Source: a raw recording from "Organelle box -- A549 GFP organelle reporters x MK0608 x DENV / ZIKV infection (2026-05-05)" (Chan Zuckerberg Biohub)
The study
Live human lung adenocarcinoma A549 cells carrying one GFP organelle marker and one mCherry virus reporter are left uninfected or infected with dengue (DENV) or Zika (ZIKV) virus, with MK-0608, an inhibitor of viral genome replication, or its solvent DMSO. Spinning-disk confocal volumes were taken every 6 h.

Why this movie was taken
It is one of 16 fields of well B2, uninfected with DMSO: a no-virus, no-drug control for the collection. Four panels show one field: top left, GFP-SEC61B (endoplasmic reticulum, ER); top right, label-free phase, one plane; bottom left, mCherry pAL40, a DENV infection sensor (from general knowledge, such sensors are ER-anchored and enter the nucleus when cut by the viral protease); bottom right, merge, GFP green, mCherry magenta. Four frames: 0, 6, 12, 18 h after the first; 0.353 µm per pixel. GFP is a maximum projection that may not span whole cells; the mCherry projection is not stated. Gamma is 0.7 and the brightest parts can saturate; bleaching, drift and focus are uncorrected. Cells may move, divide or detach unseen between frames. The field was not chosen for its content and may be uneventful.

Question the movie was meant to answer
Without virus or drug, how do the cells, the ER marker and the sensor's location and brightness look over 18 h, and does anything change?

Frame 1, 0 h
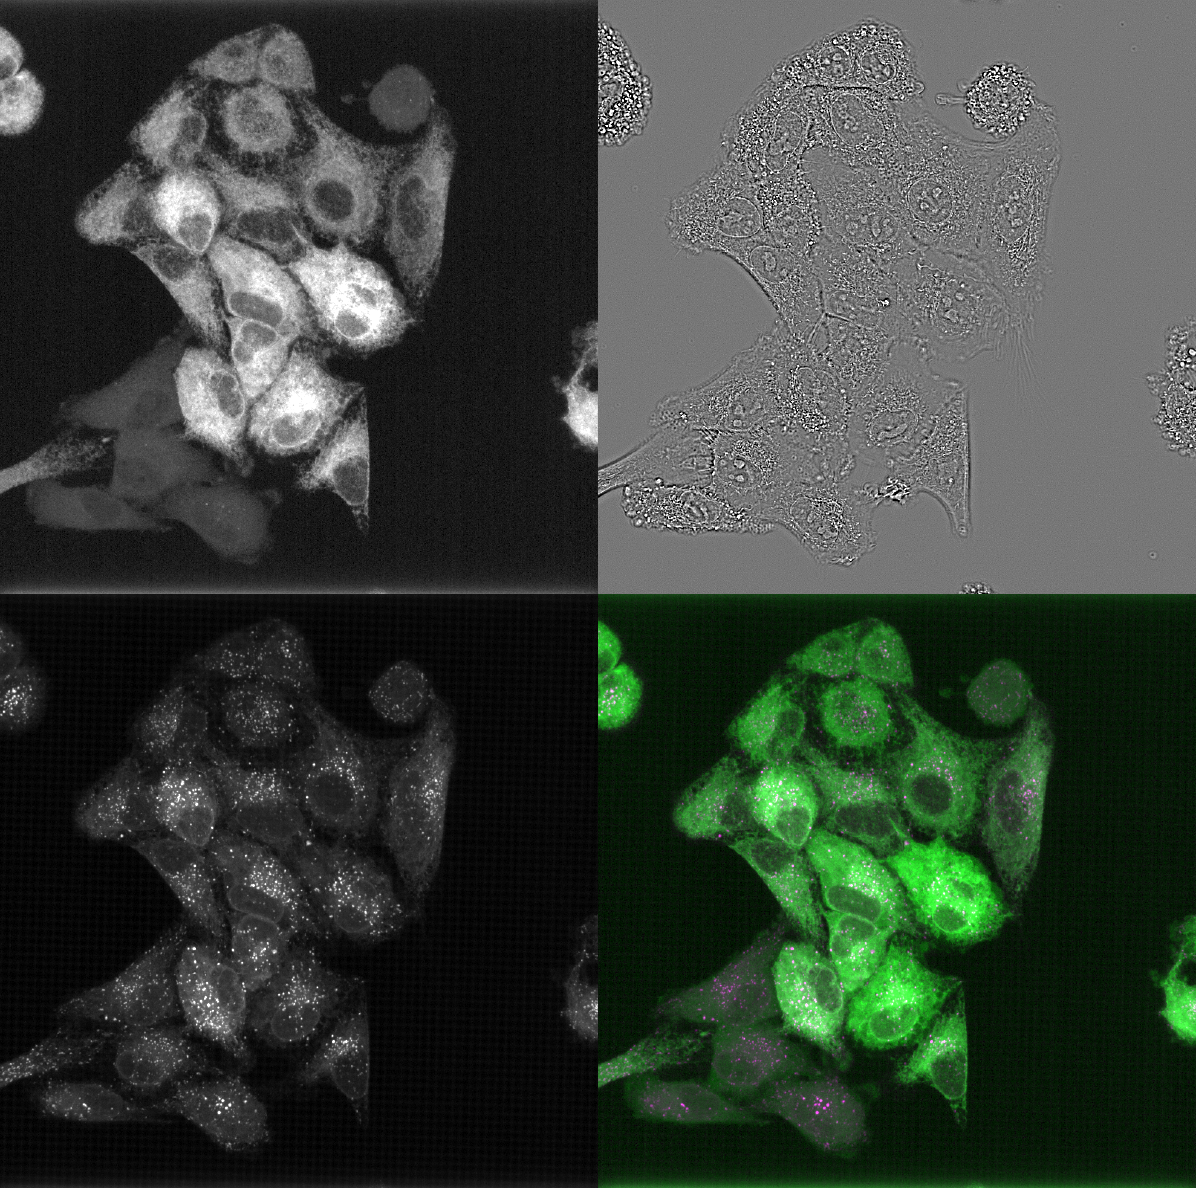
These A549 cells, an alveolar-type cancer line, grow as a cohesive epithelial island with free edges. SEC61B is a subunit of the translocon, through which new secretory and membrane proteins enter the ER, so its GFP tag maps the membrane network that flaviviruses remodel for replication. The mCherry sensor should stay tethered to the ER and out of the nucleus unless viral protease cuts it. With neither virus nor drug, this field tests how stable both patterns are on their own.

At the start most cells look healthy and spread: phase shows nuclei with distinct nucleoli, and SEC61B forms a fine peripheral mesh, dense perinuclear ER and clear nuclear rims. Expression differs severalfold between neighbours, and a few cells at the island's lower-left end have only weak, diffuse GFP, probably because they express little or no tagged SEC61B. They still carry sensor signal, so the two reporters vary independently.

The sensor gives a faint cytoplasmic haze with mostly darker nuclei and some thin nuclear rims, as expected if uncut and ER-bound, plus many bright perinuclear puncta. These may be lysosomes, where mCherry persists (PMC3931630), or aggregates; without a lysosomal marker I cannot tell. One rounded, granular cell at the upper-right edge is also low in GFP, shows no clear nuclear shadow and keeps a thin process; it could be dividing, loosely attached or dying. Its granules alone do not decide, since compact cells at both side margins are just as granular.

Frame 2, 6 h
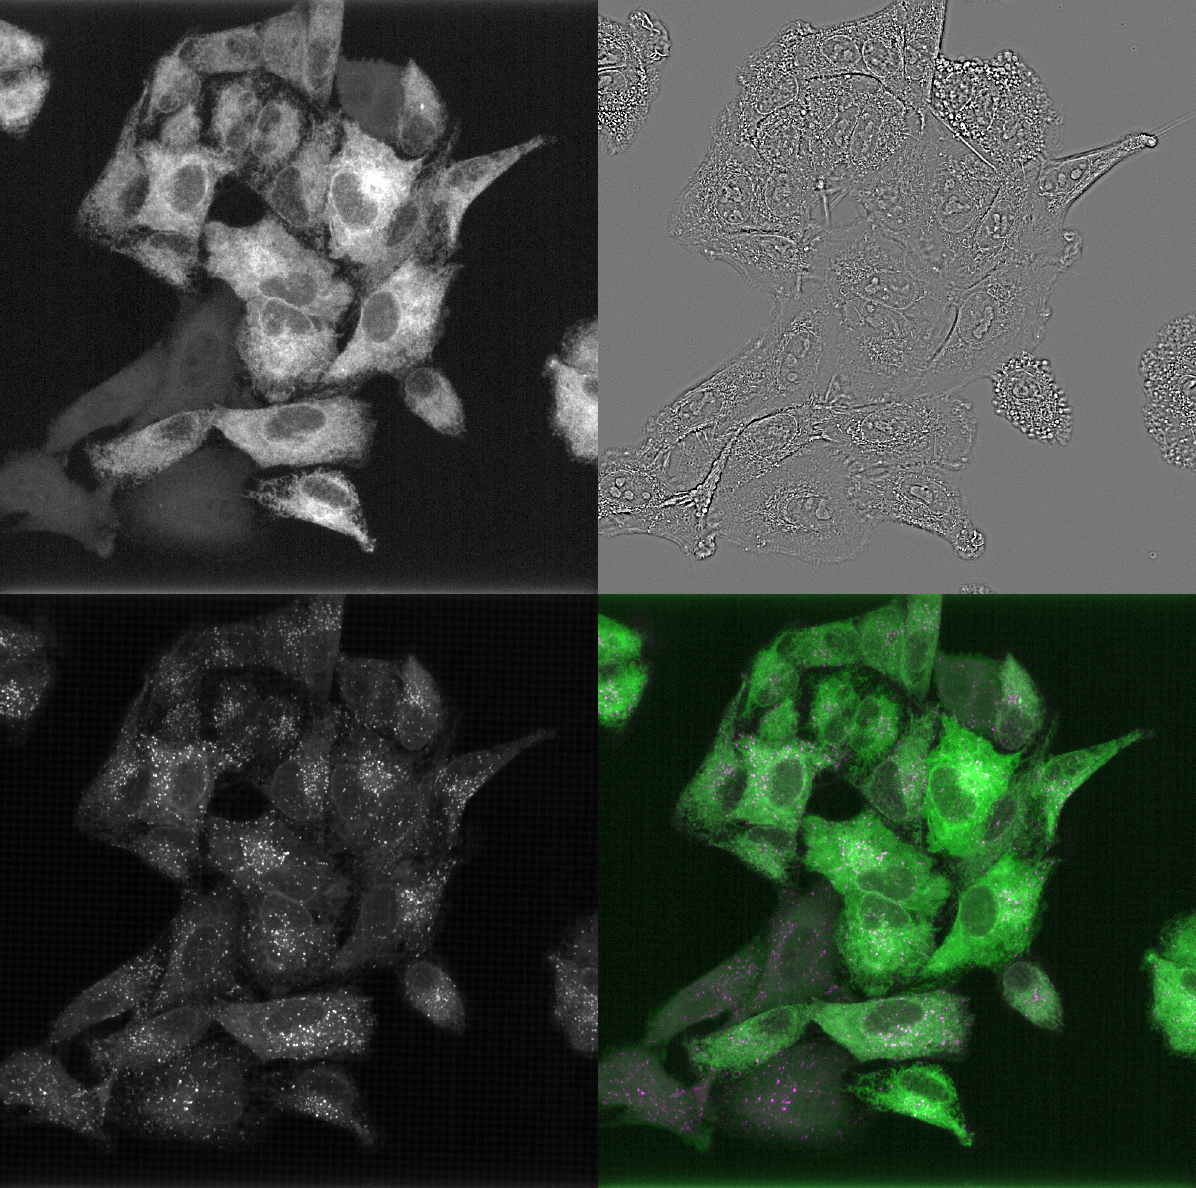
The epithelial island is remodelling and enlarging as its cells crawl and spread, which A549 cells do without infection; cells now cover about half the field, up from about 43%. Several outlines have changed too much to follow individually over 6 h. One cell on the right now stretches outward into a thin process, and a small, compact, granular cell has appeared just off the island's lower-right margin. A pocket lacking both reporters has opened inside the island, either a true gap or a thin, ER-poor cell edge. Beneath the upper margin, two smaller cells of similar GFP level sit where one round cell lay, probably daughters of an unseen division.

A flatter, dim-GFP patch with a ragged edge and coarse granules now occupies the rounded cell's place, and it holds two nuclei. If this is the same cell, it was probably rounded for mitosis and has respread as two daughters, or as one binucleate cell, rather than dying. An adjoining brighter cell is granular too and carries a compact SEC61B spot.

SEC61B keeps its mesh and nuclear rims. Its brightest signal has fallen by about a fifth while the typical level holds, and other uninfected fields lost less than a tenth, so flattening or local rearrangement of the brightest cells fits better than bleaching everywhere. The lower-left group remains dim, supporting low expression. The sensor stays punctate, with nuclei still mostly darker than cytoplasm, so there is no sign of cleavage.

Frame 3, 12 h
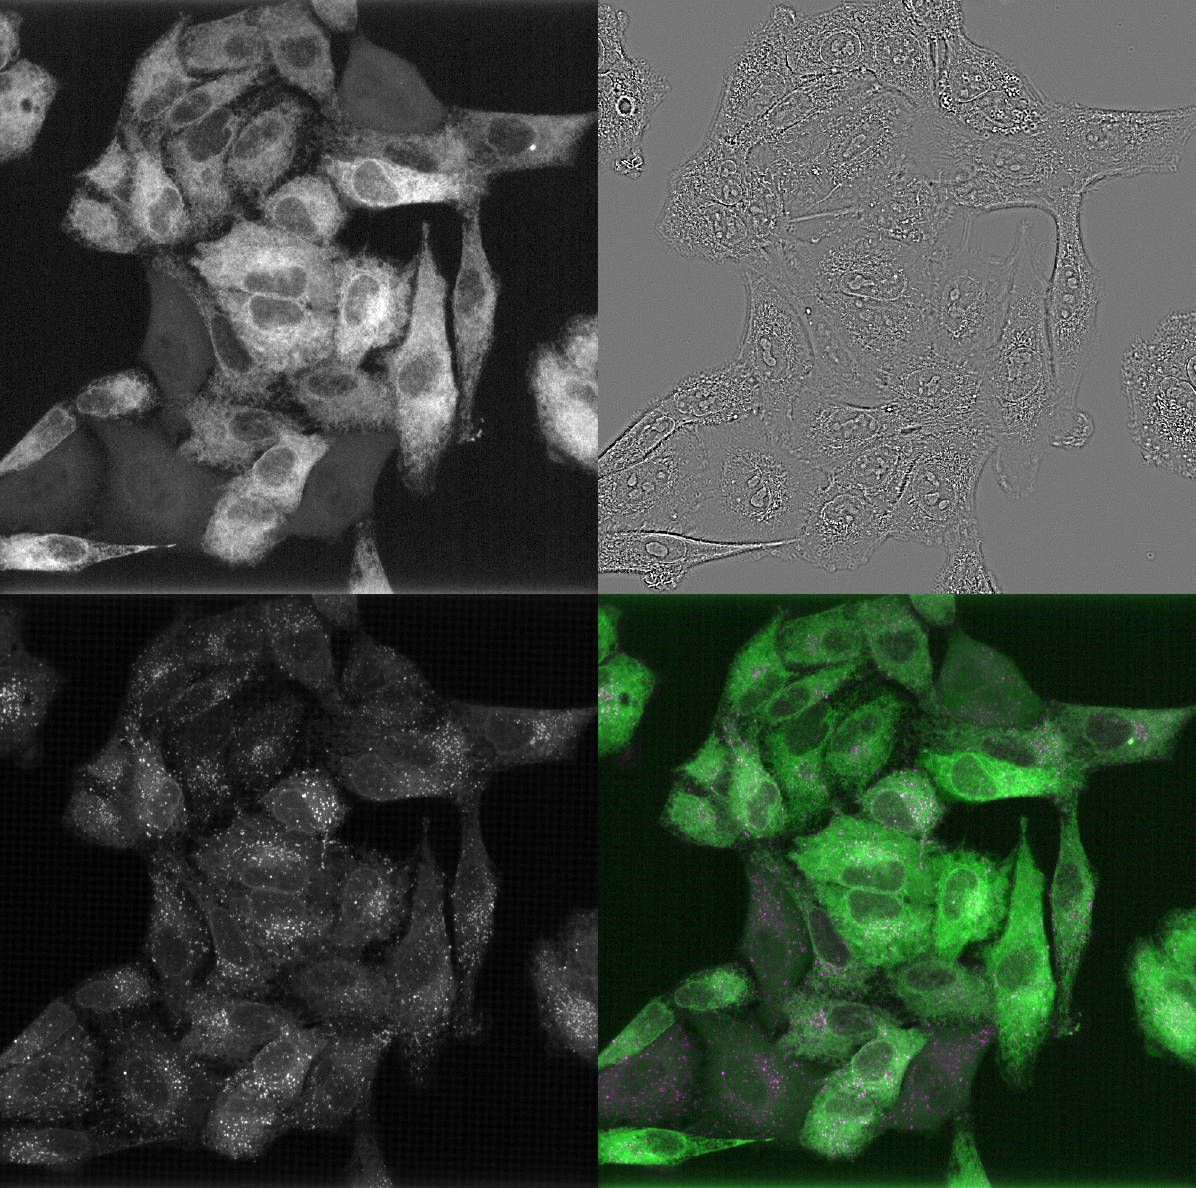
The island keeps rearranging and spreading as its cells migrate and trade neighbours, and cells now cover over 60% of the field. They have closed over the interior pocket, while a wider gap has opened on the right. Spindle-shaped cells border it, stretched along their long axes, probably pulled between their adhesions and neighbours. A compact SEC61B spot seen in an upper-right cell at 6 h now lies in a cell reaching outward; if it marks the same cell, which already bordered free space, that cell has crawled about 40 µm farther out, or some 7 µm per hour. Cohesion still holds locally, since the central pair with apposed nuclei stays together.

The dim upper-right patch still holds two nuclei, now with a line between them, and its granules have become ring-like vesicles toward the edges. Near the lower margin, two touching cells are similar in both SEC61B and sensor haze, as was a single cell nearby earlier, so they may be daughters, though no mitosis was captured. The small granular cell is no longer found off the lower-right margin; it may have spread or moved.

SEC61B retains its mesh and nuclear rims even in stretched cells, and dim cells persist, so low expression looks stable. The sensor remains punctate without clear nuclear accumulation: large shape changes alone have not mimicked infection. Its brightest puncta stand less far above the haze than at the start, although they remain as densely packed.

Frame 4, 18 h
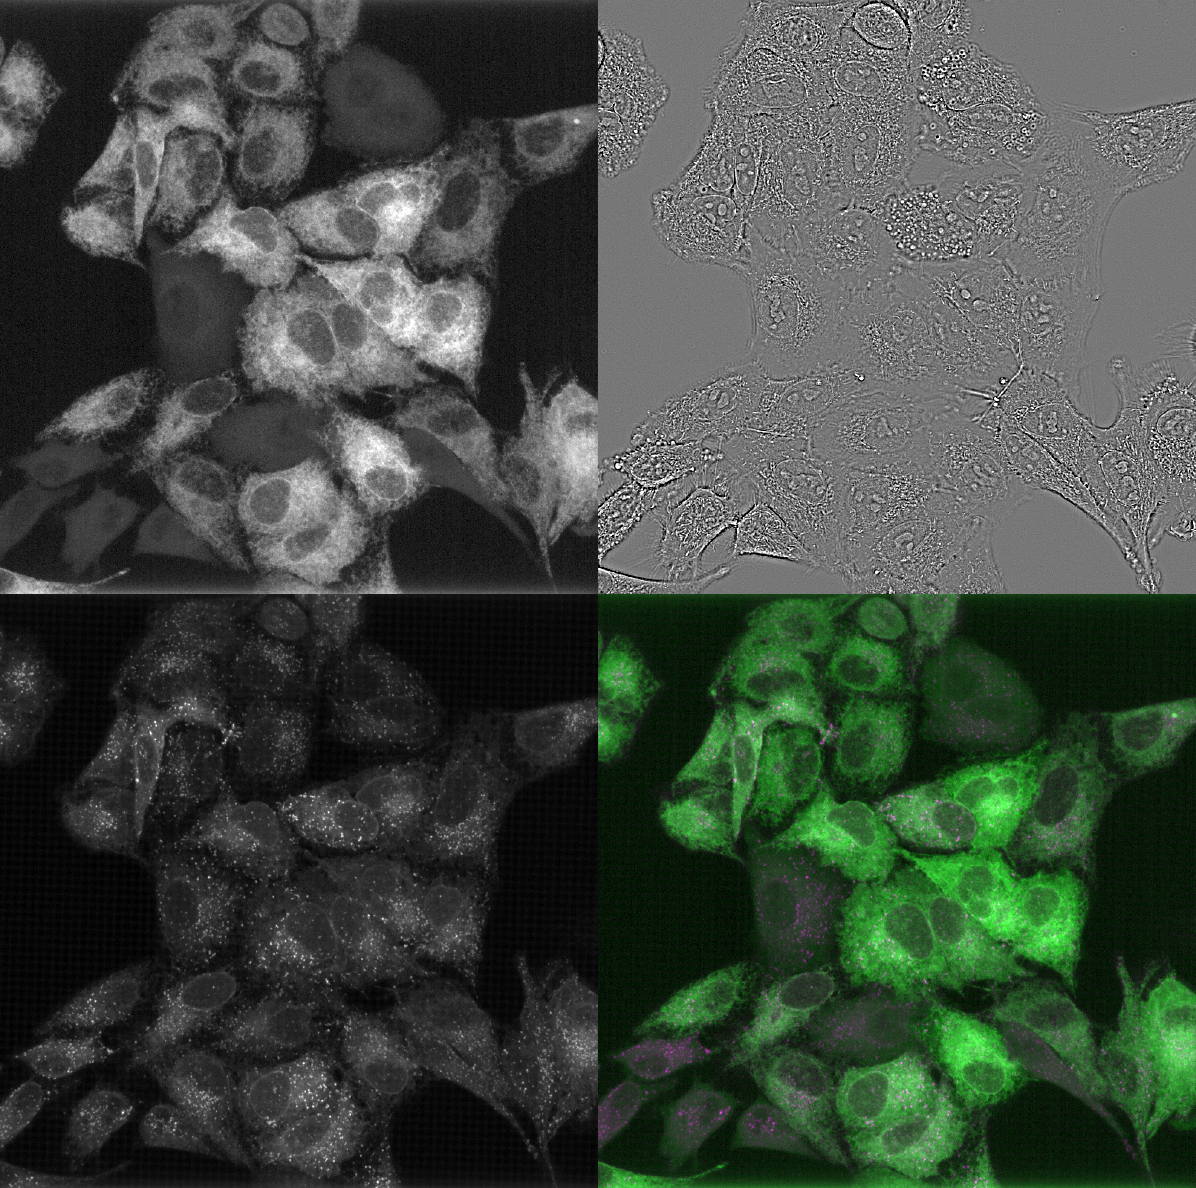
The island closes part of its gap and reorganises again: the spindle cells beside it have lost that shape or moved, and broad, spread cells now line a smooth, concave free edge, probably held taut between adhesions. Lower down, tapered cells, one of them low in GFP, now link the island to the formerly separate cells on its right. The upper-right cell still carries its compact SEC61B spot, supporting the earlier tracking.

Low-GFP cells have multiplied or moved in. At lower left, two large ones have given way to four small ones, and across the lower half they number about seven, up from four at 12 h. Two divisions could explain the four small cells but leave one more that needs another division or an arrival. At the upper margin, a compact, sharply outlined oval about 18 µm long has diffuse SEC61B and sensor and no nuclear shadow. Since the ER marker fills it too, it is more likely a rounded cell, perhaps in mitosis, than a sensor-filled nucleus.

One compact central cell is packed with coarse granules but keeps a smooth nuclear rim; these could be vacuoles, lipid droplets or lamellar bodies, so infection is not needed for this appearance. Two bright neighbours each show a small extra nuclear profile. In one, sensor and phase trace a single continuous outline, so a lobe fits better than a micronucleus.

SEC61B keeps its mesh and rims, and the sensor stays punctate without clear nuclear accumulation, but its brightest puncta continue to dim while its haze holds. Over 18 h the visible nuclei have risen from about 24 to 37, by division, arrival or both: cell number and arrangement change far more than reporter location.

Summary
These uninfected A549 cells form a cohesive but mobile epithelial island that also grows: cells crawl, stretch and exchange neighbours, their cover rises from about 43% to 67% of the field, and visible nuclei go from about 24 to 37 by division, arrival or both. At 0 h most cells were spread, with SEC61B marking a peripheral ER mesh, dense perinuclear ER and nuclear rims. By 6 h a process had extended from the right side, an interior pocket lacking both reporters had opened, and a rounded low-GFP cell had apparently given way to a flat patch with two nuclei, suggesting an unseen division; a second likely daughter pair lay beneath the upper margin. By 12 h cells covered the pocket while spindle-shaped cells bordered a new gap. By 18 h that gap had partly closed behind a smooth concave edge, tapered cells linked the island to neighbours on its right, and low-GFP cells in the lower half had risen from four to about seven. The ER kept its basic organisation throughout. The sensor stayed a cytoplasmic haze with bright puncta, as expected if uncut, although cleavage itself was not measured. Puncta may be lysosomal mCherry or aggregates.

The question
The movie answers this partly. All four frames show viable-looking, motile cells, with no sign of widespread death. SEC61B keeps its mesh and nuclear rims, with persistent cell-to-cell differences in level. The sensor stays cytoplasmic and punctate, and most nuclei remain darker than cytoplasm; a few look similar in brightness, but none shows clear accumulation. The main changes are cell number, arrangement and shape. Brightness is not fully stable. SEC61B's brightest signal fell by about a fifth by 6 h while its typical level held, which points to the brightest cells rather than general bleaching. The sensor's puncta dimmed steadily, the brighter ones losing about 40% of their contrast over 18 h, while their density and the haze barely changed. Four other uninfected fields, one of them with MK-0608, show a similar loss, so it is not peculiar to these cells; focus, bleaching and turnover of the puncta cannot be separated. Infected wells should be judged against this drift. One field sampled every 6 h cannot establish division rates or rare events.

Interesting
Low-GFP cells recur in every frame, with diffuse signal instead of an ER mesh, yet carry sensor puncta. They could have lost or silenced tagged SEC61B, or show mainly autofluorescence. Persistence is fairly certain, inheritance only probable. Sorting and regrowing them, with genotyping and SEC61B blots, would test this.

A compact SEC61B spot appears in an upper-right cell at 6, 12 and 18 h. If it is one structure, it lasts at least 12 h and could be an ER whorl or aggregate. Identity is moderately sure, cause unknown. Faster imaging and correlative electron microscopy would test this.

Coarse granules fill some cells from the first frame: compact cells at both side margins, the rounded low-GFP cell and the two-nucleus patch that takes its place, and a compact central cell at 18 h, none with overt death. They could be lamellar bodies, which A549 cells form in long-term culture (PMC7036965), lipid droplets or vacuoles; their presence is clear, their identity is not. Lipid dyes, LAMP1 and ABCA3 staining would distinguish them.

